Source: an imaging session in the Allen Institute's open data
# A motor cortex that discharges every two seconds, and stops when the mouse licks

This session was meant to show a mouse learning to control one neuron. The neuron showed no sign of learning, but the cortex around it was doing something remarkable. About every two seconds, in an awake animal, all 23 recorded cells brightened at once. A fifth of a second later, a few of them often burst. The brightening repeated some 760 times in half an hour, and broke off for about three seconds when the mouse drank.

These events resemble interictal spikes, the brief synchronous discharges that epileptic cortex produces between seizures. No electrode was present to confirm this, so I call them simply discharges. They are probably a peculiarity of this transgenic animal. They nevertheless act as a repeated natural probe, showing which neurons a synchronous volley recruits, how that depends on the animal's situation, and what stops the volleys.

## The circuit and the experiment

Excitatory neurons in layer 2/3 of primary motor cortex receive input from the thalamus and other cortical areas. They excite one another and the deeper output layers, and local interneurons hold them in check. Here they were imaged 125 µm below the surface, at 19 frames per second, in a seven-month-old female mouse. Her excitatory neurons made the calcium indicator GCaMP6s (Slc17a7-Cre;Camk2a-tTA;Ai94). The experimenter picked the 23 cells, two or three of which may be parts of one neuron.

Six minutes of rest were followed by 24 minutes of a brain-computer interface task. On each of 105 trials a water spout withdrew and a tone sounded. One cell, the conditioned neuron, then drove the spout forward whenever its fluorescence exceeded a fixed threshold, and faster the brighter it was. Nine steps within ten seconds brought the water within reach. After each trial the rig logged 1–4 s of blue light, with no record of its target, and then waited for the neuron to fall quiet. Mice typically raise the conditioned neuron's activity within tens of trials in this task (Daie et al., 2026, bioRxiv preprint). This mouse's earlier training is not recorded.

Signal sizes below are percentages of baseline fluorescence. Each cell's signal includes light from the neuropil, the mesh of axons and dendrites around it. The "shared signal" is the part common to the cells, and a cell's "own" signal is what remains without it.

## 1. The cortex discharges in an all-or-none rhythm

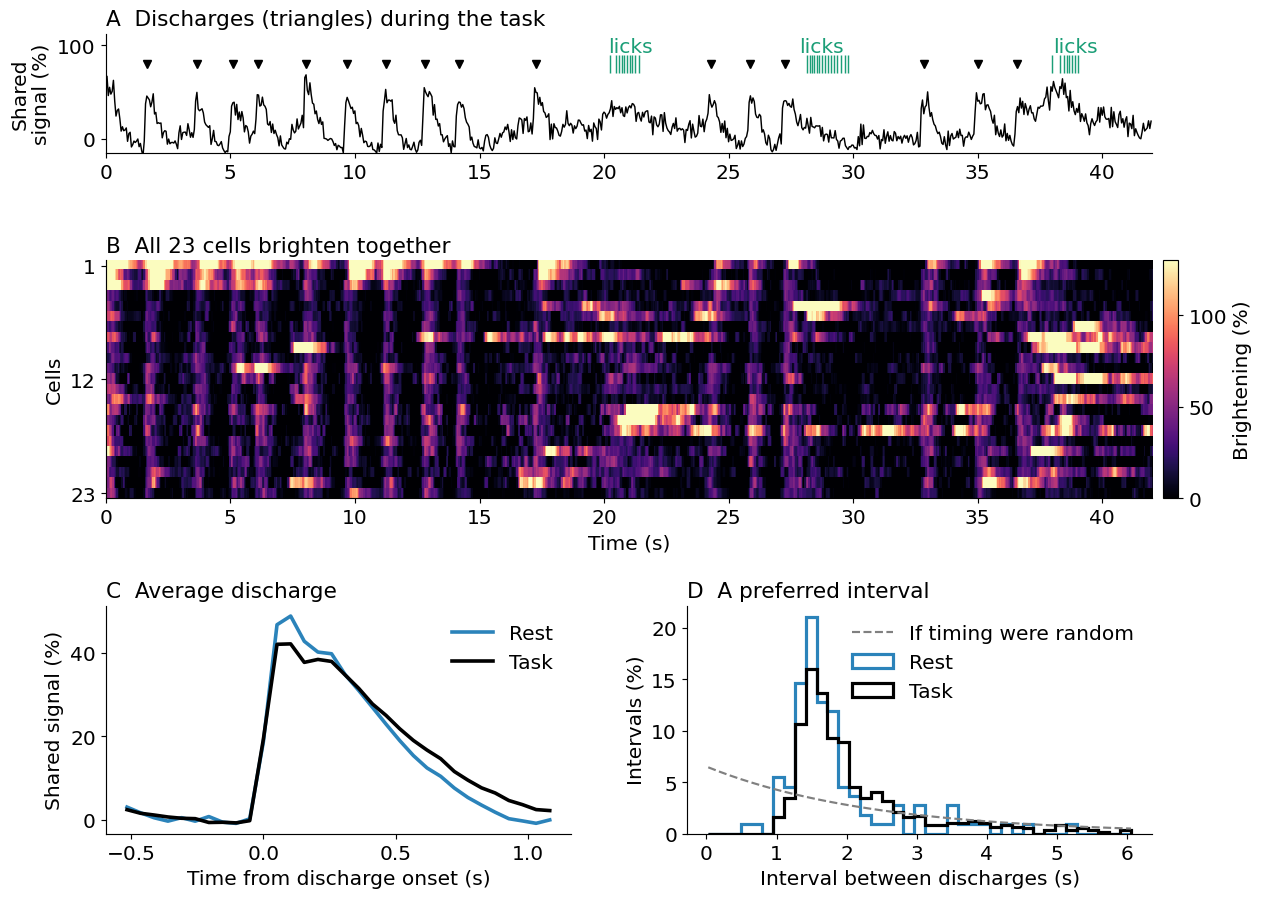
The cortex produced 599 discharges during the task, or 25 per minute. It produced 161 at rest, about 30 per minute of usable recording. The shared signal rose within 0.1 s, by a median of 40% in the task and 46% at rest, and had fallen halfway about half a second after onset. Every cell brightened, with typical rises between 23% and 57%. Two separate sets of cells agreed on about 90% of the events.

The discharges kept a loose beat. The median interval was 1.75 s in the task and 1.6 s at rest. Fewer than 2% of task intervals were shorter than a second, where random timing would give about a third. Size varied by only about a quarter. The peak did not grow with the length of the preceding wait (correlation −0.05), and long waits ended in somewhat smaller rises from a higher floor. The generator thus behaves like a trigger that needs a second to recover and then fires fully or not at all. Slow inhibition or an afterhyperpolarisation could set that recovery time.

Brain motion, sampled about once a second, does not explain the events. Away from rewards, the tissue was displaced by 0.6 µm both during discharges and between them. It was displaced three times as far during licking, when discharges were absent. Nor does the task create them, since they were fully present at rest.

Other work supplies a likely identity. Steinmetz et al. (2017, eNeuro) found epileptiform events in several GCaMP6 transgenic lines. Those events came at 0.1–0.5 per second, had a refractory period of 0.5–1 s, and were largest over somatosensory, motor and frontal cortex. They were common in some crosses carrying Ai93, where suppressing the indicator early in life prevented them. They also appeared in one of four mice with its sister transgene Ai94, which this mouse carries under a different Cre driver. The present rate, 0.42 per second, fits, although this cortex had also received a window and two injections of unrecorded content three months earlier. A slow oscillation of drowsy cortex is the main alternative, but it sits poorly with a rhythm that ran at nearly the same pace during rest and during a thirsty animal's task.

The first rise was similar in busy cells and nearly silent ones. My reading is that it comes mostly from the neuropil, and need not mean that all 23 neurons fired.

## 2. Four neurons burst a fifth of a second after the discharge

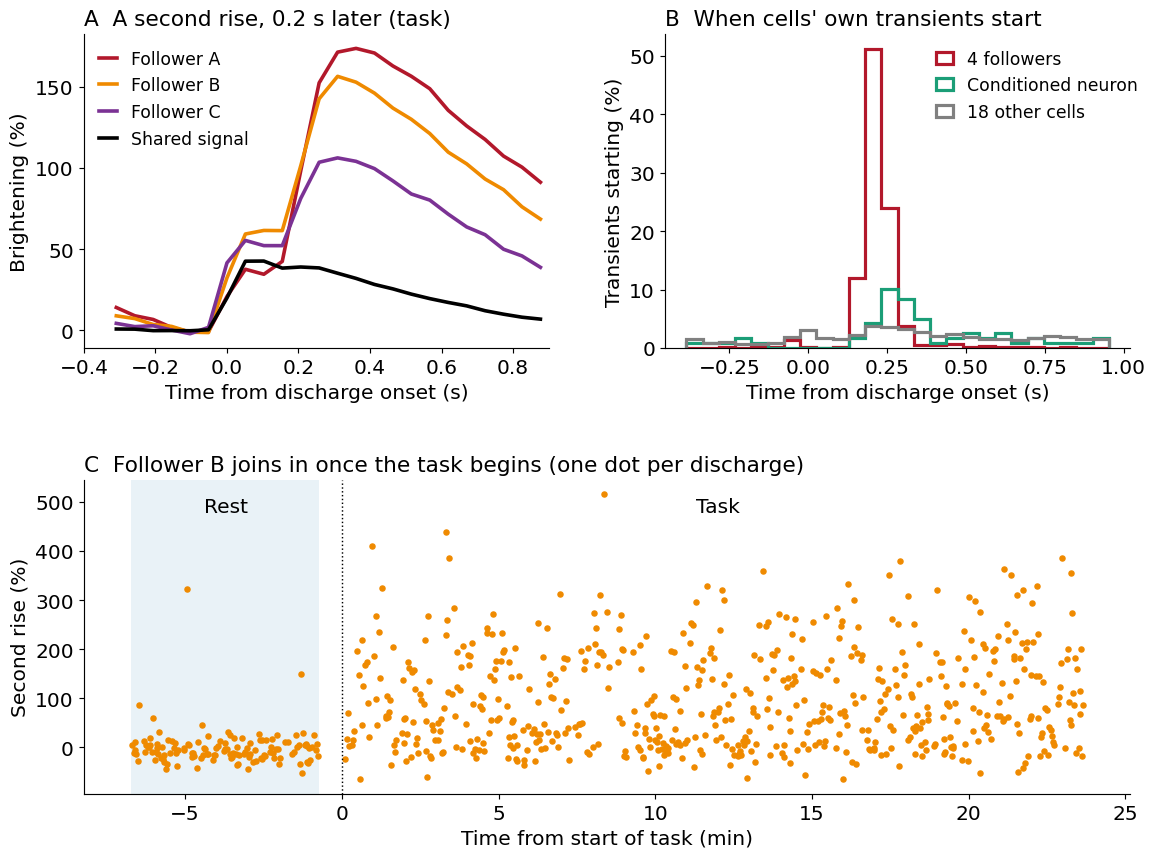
Four cells did fire unmistakably, and they fired late. I call them followers A to D. The three strongest rose with the shared signal, held level for about a tenth of a second, and then rose again, reaching 100–170% on average in the task.

The followers were active at almost no other time. During the task, 97%, 94%, 83% and 84% of their own sharp calcium transients began 0.15–0.45 s after a discharge, a window that covers only 13% of the time. A, B and C started after 0.21–0.22 s on average, and D after 0.26 s. The scatter was about 0.04 s, less than one imaging frame. A transient in one of these cells therefore says little except that a discharge has just occurred.

The conditioned neuron felt the same pull weakly, beginning 30% of its 119 transients in that window. The other 18 cells began about 18% of theirs there, and only 15% of their larger ones, which is close to chance. The late excitation thus drives only a few of these cells reliably.

The delay is far too long for direct synaptic excitation, and suggests a rebound from inhibition. In awake mice, an electrical pulse to deep cortex evokes brief excitation, about 120 ms of silence, and then rebound firing at about 190 ms, led by the thalamus (Claar et al., 2023, eLife). A spontaneous discharge may set off the same loop. Alternatively, each discharge could cause a small twitch whose sensory feedback excites the followers. The brain showed no matching jolt, but a whisker or paw twitch could have gone unseen.

## 3. More followers join during the task, though the discharge is no larger

At rest, follower B gave a second rise of more than 50% after only 3% of discharges. In the task it did so after 60%. Follower C went from 2% to 42%, and A from 45% to 88%. The discharges themselves added the same amount of light in both periods, on a slightly brighter baseline in the task, so a stronger volley is unlikely to be the cause. Even within the task, the size of a discharge did not predict the response of B and C (correlation −0.02).

The change came quickly and then held. B answered one of the task's first seven discharges and C answered none. From about 30 s onward, just after the third reward, they answered 16 and 11 of the next 20. Between the first and last thirds of the task, their response rates crept up by only about ten percentage points. B responded as often between trials as during them (62% and 59%), so the change was not tied to the trials themselves.

The cells did not simply drift into focus. With the brain in matching positions, B still answered 1% of discharges at rest and 60% in the task. The increase was also not universal, because follower D fell from 17% to 8%.

The three strong followers joined in a consistent order. When C fired, B fired 91% of the time, and when B fired, A fired 99% of the time. Neurons with different thresholds for one fluctuating input would behave this way. A and B are unlikely to be one cell seen twice, since B stayed silent through 17 of A's 20 large bursts at rest. Some shared light between B and C is harder to exclude.

My guess is that engagement in the task, through acetylcholine, noradrenaline or steady synaptic drive, brings these cells close enough to threshold for the rebound to fire them. Arousal was not measured, and the passage from rest to task happened only once, bringing water, sounds and blue light together. The observation still carries a warning. B and C look like strongly task-activated neurons, although their firing is timed by the discharges.

## 4. Discharges stop during drinking, and the pause outlasts the licking

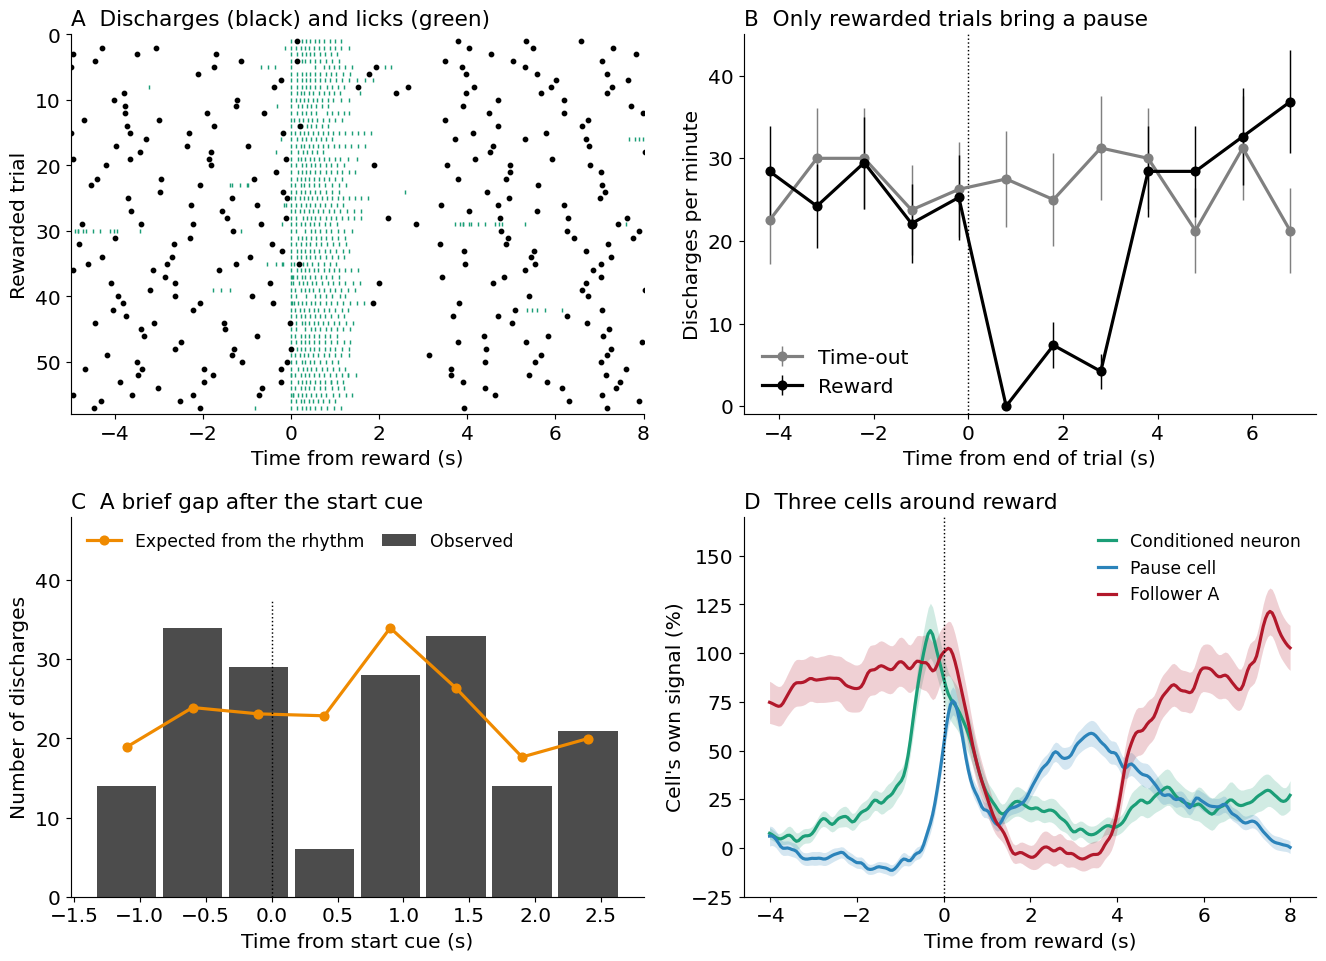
From 0.3 to 1.5 s after the 57 rewards, the cortex produced no discharges at all, where 29 would be expected. Over the three seconds from 0.3 to 3.3 s it produced 11, against 72 expected. None of 2,000 random shifts of the discharge times gave fewer than 53. Time-outs brought no pause, and the rate after them stayed at 28 per minute.

The mouse licked the spout for a median of 1.25 s, but the next discharge came a median of 4.0 s after reward. The rhythm then resumed at its usual rate or slightly above. The first discharge back was a little smaller than the rest, with a peak of 41% against 46%, so the pause built up no extra force.

The discharges were not merely hidden by other activity. Follower A, an independent witness, gave 6 transients during these pauses where 38 were expected.

Water appears unnecessary. In 16 bouts of unrewarded contact with the spout, one discharge occurred where ten were expected, although in about half of such bouts the rhythm had already stopped. Nor does the pause seem special to licking. Away from rewards, the rate fell to 18 per minute during the largest brain shifts, against about 30 when the brain was still. The session's two longest gaps, 17 and 14 s, came without reward, while the brain was displaced by 4–5 µm and something touched the still-distant spout, perhaps a paw during grooming. Bursts of the conditioned neuron that fell outside reward periods were followed by no pause.

The blue light cannot have started the pause, because it came on 2.3 s after reward. It did overlap the pause's tail, but longer pulses brought no clearly longer pauses, and about half the time the rhythm resumed with the light still on. After time-outs it changed neither the discharge rate nor any cell's activity detectably.

The probable mechanism is that movement, of the tongue and jaw or of the body, puts motor cortex and thalamus into an active, desynchronised state in which neurons cannot be gathered into one volley. Swallowing and mouth movements that miss the spout could account for the pause's long tail. This session cannot separate movement from the arousal that accompanies it.

## 5. The start of a trial opens a half-second gap

A sudden sound might be expected to trigger a discharge in an excitable cortex. Here the cue raised the shared signal by only about 11%, a quarter of a discharge, and a lull followed. Between 0.15 and 0.65 s after the tone, 6 discharges occurred. The rhythm predicted 23, given the time elapsed since each previous discharge. Follower A again agreed, firing at about a third of its usual rate. By about one second the rhythm had recovered.

Waiting for the conditioned neuron to fall quiet ties trial starts loosely to the rhythm, but the same rule applied at other moments produces no gap. The result is nevertheless less secure than the licking pause. The deficit was clear after rewarded trials and weaker after failures, and the cue's own response can be hard to tell from a small discharge. The spout also withdrew just before the tone, and either event could be responsible.

Human interictal discharges become less frequent when a patient attends to a stimulus (Meisenhelter et al., 2021, Cerebral Cortex Communications). A brief alerting response, or a wave of inhibition following the cue's excitation, could be doing something similar here.

## 6. Ordinary task signals survive between the discharges

The circuit still marked the events of a trial. Besides the conditioned neuron, four cells were excited at trial start and about five around reward. The strongest start cell rose within 0.1 s of the tone, by 63% on average. It responded more after a failed trial than after a rewarded one (83% against 46%), but the difference followed the spout's position more than the drink. The cell rose by about 105% after failures that left the spout far away, and by only 26% after the 12 near misses. A long withdrawal just before the tone may blunt its response, though this is only suggestive.

The conditioned neuron peaked 0.3 s before reward, as the task's rule all but guarantees. A partner cell that had no control over the spout rose just as strongly and peaked at reward. The two were already correlated at rest (0.30, against 0.42 in the task), which suggests that they shared input before the task began.

One neuron, the "pause cell" in the figure above, marked both ends of drinking. It peaked 0.2 s after reward, dipped as licking went on, and rose again after licking ended, with a second peak at 3.4 s. The second response followed 81% of rewards and was absent, on average, after time-outs, which brought the same blue light. It may reflect swallowing or the end of the lick bout. The cell was active when the followers were silent, but its activity predicted the length of the pause only weakly (correlation 0.27), so there is little reason to think it holds the discharges off.

## 7. The conditioned neuron did not learn, and discharges leaked into its feedback

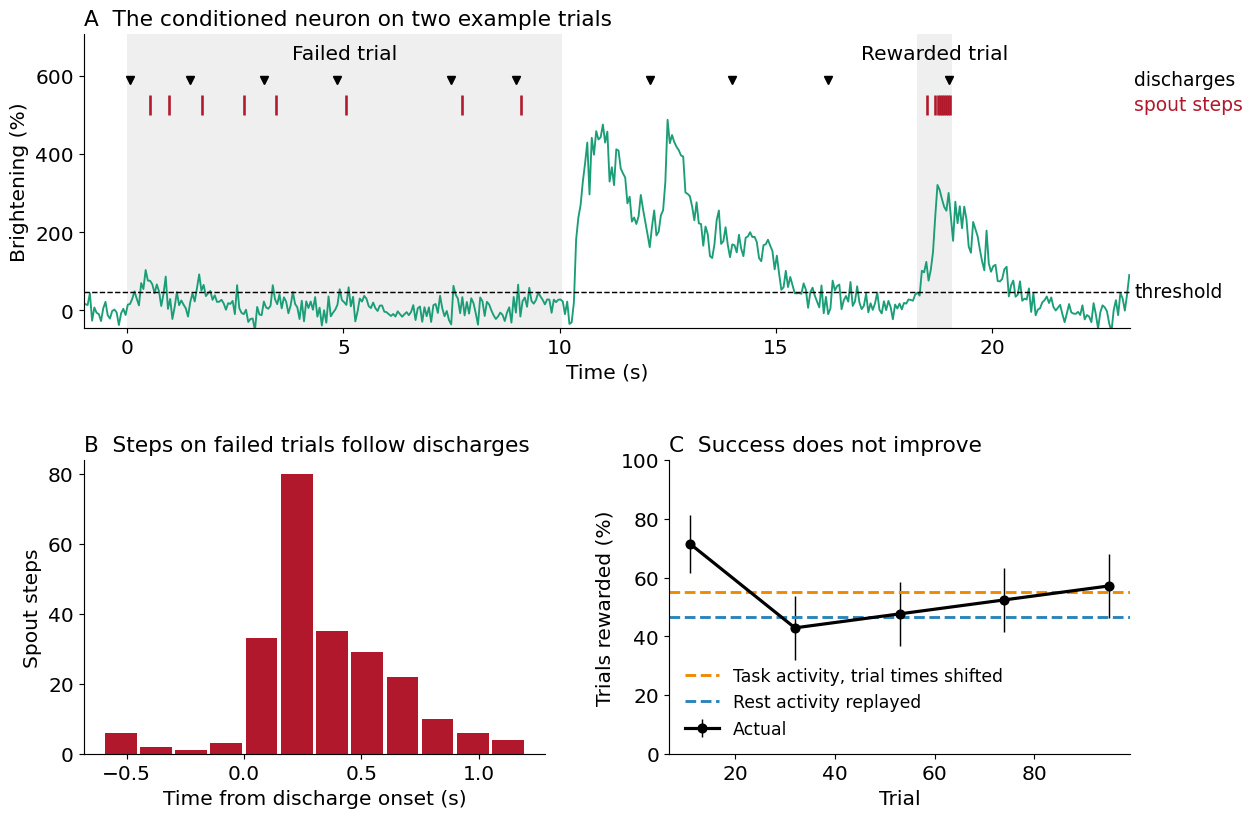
The mouse earned water on 57 of 105 trials. She succeeded on eight of the first ten, but the three thirds of the session yielded 21, 17 and 19 rewards. The conditioned neuron produced large bursts, doublings of its own signal, 3.5 times a minute at rest and 3.4 times a minute in the task. Their number drifted down across the thirds of the task, from 33 to 27 to 21.

The neuron did not aim its bursts at the trials either. Only 48% fell in the response periods, which filled 56% of the time. A replay of the spout's rule, which reproduces 102 of the 105 real outcomes, shows what this activity was worth. With trials placed at arbitrary times, the neuron would have won 55% of them, against the actual 54%. Its resting activity would have won 46%, or 54% after allowing for a small difference in baseline brightness.

Meanwhile the discharges were moving the spout. The threshold lay 47% above the neuron's baseline, and a discharge lifted its signal by about 30%, close enough for noise or a little firing to cross the line. On failed trials the spout still made a median of five of its nine steps. Of those steps, 63% came within half a second of a discharge, a window covering 25% of the time. Without the discharges, noise would still have supplied about three of the five. Rewarded trials showed no overall excess (23% against 24%), and the spout typically covered five steps in their final second.

Discharges could nudge the spout but could hardly win. The shared signal and noise alone would have earned 2 rewards in 105 trials. The mouse thus received two kinds of feedback: rapid advances driven by the neuron's own bursts, and a slow creep driven by discharges and noise in roughly equal parts. The creep may have obscured which activity mattered. That is a guess, since a single session without learning can have many causes.

## What this cortex shows

In this one mouse, the timing of the discharges and their effect on neurons varied separately. Second by second, discharges gave way to drinking, to other large movements and, briefly, to the start of a trial. Over many minutes, from rest to task, the set of neurons that answered them changed, while the discharge itself hardly did. The epileptiform identity of the events and the thalamic origin of the late bursts are inferences from other work. Electrodes in cortex and thalamus would test both, and the prediction is specific: a sharp cortical spike, a short silence, and a thalamic burst just before the followers fire.

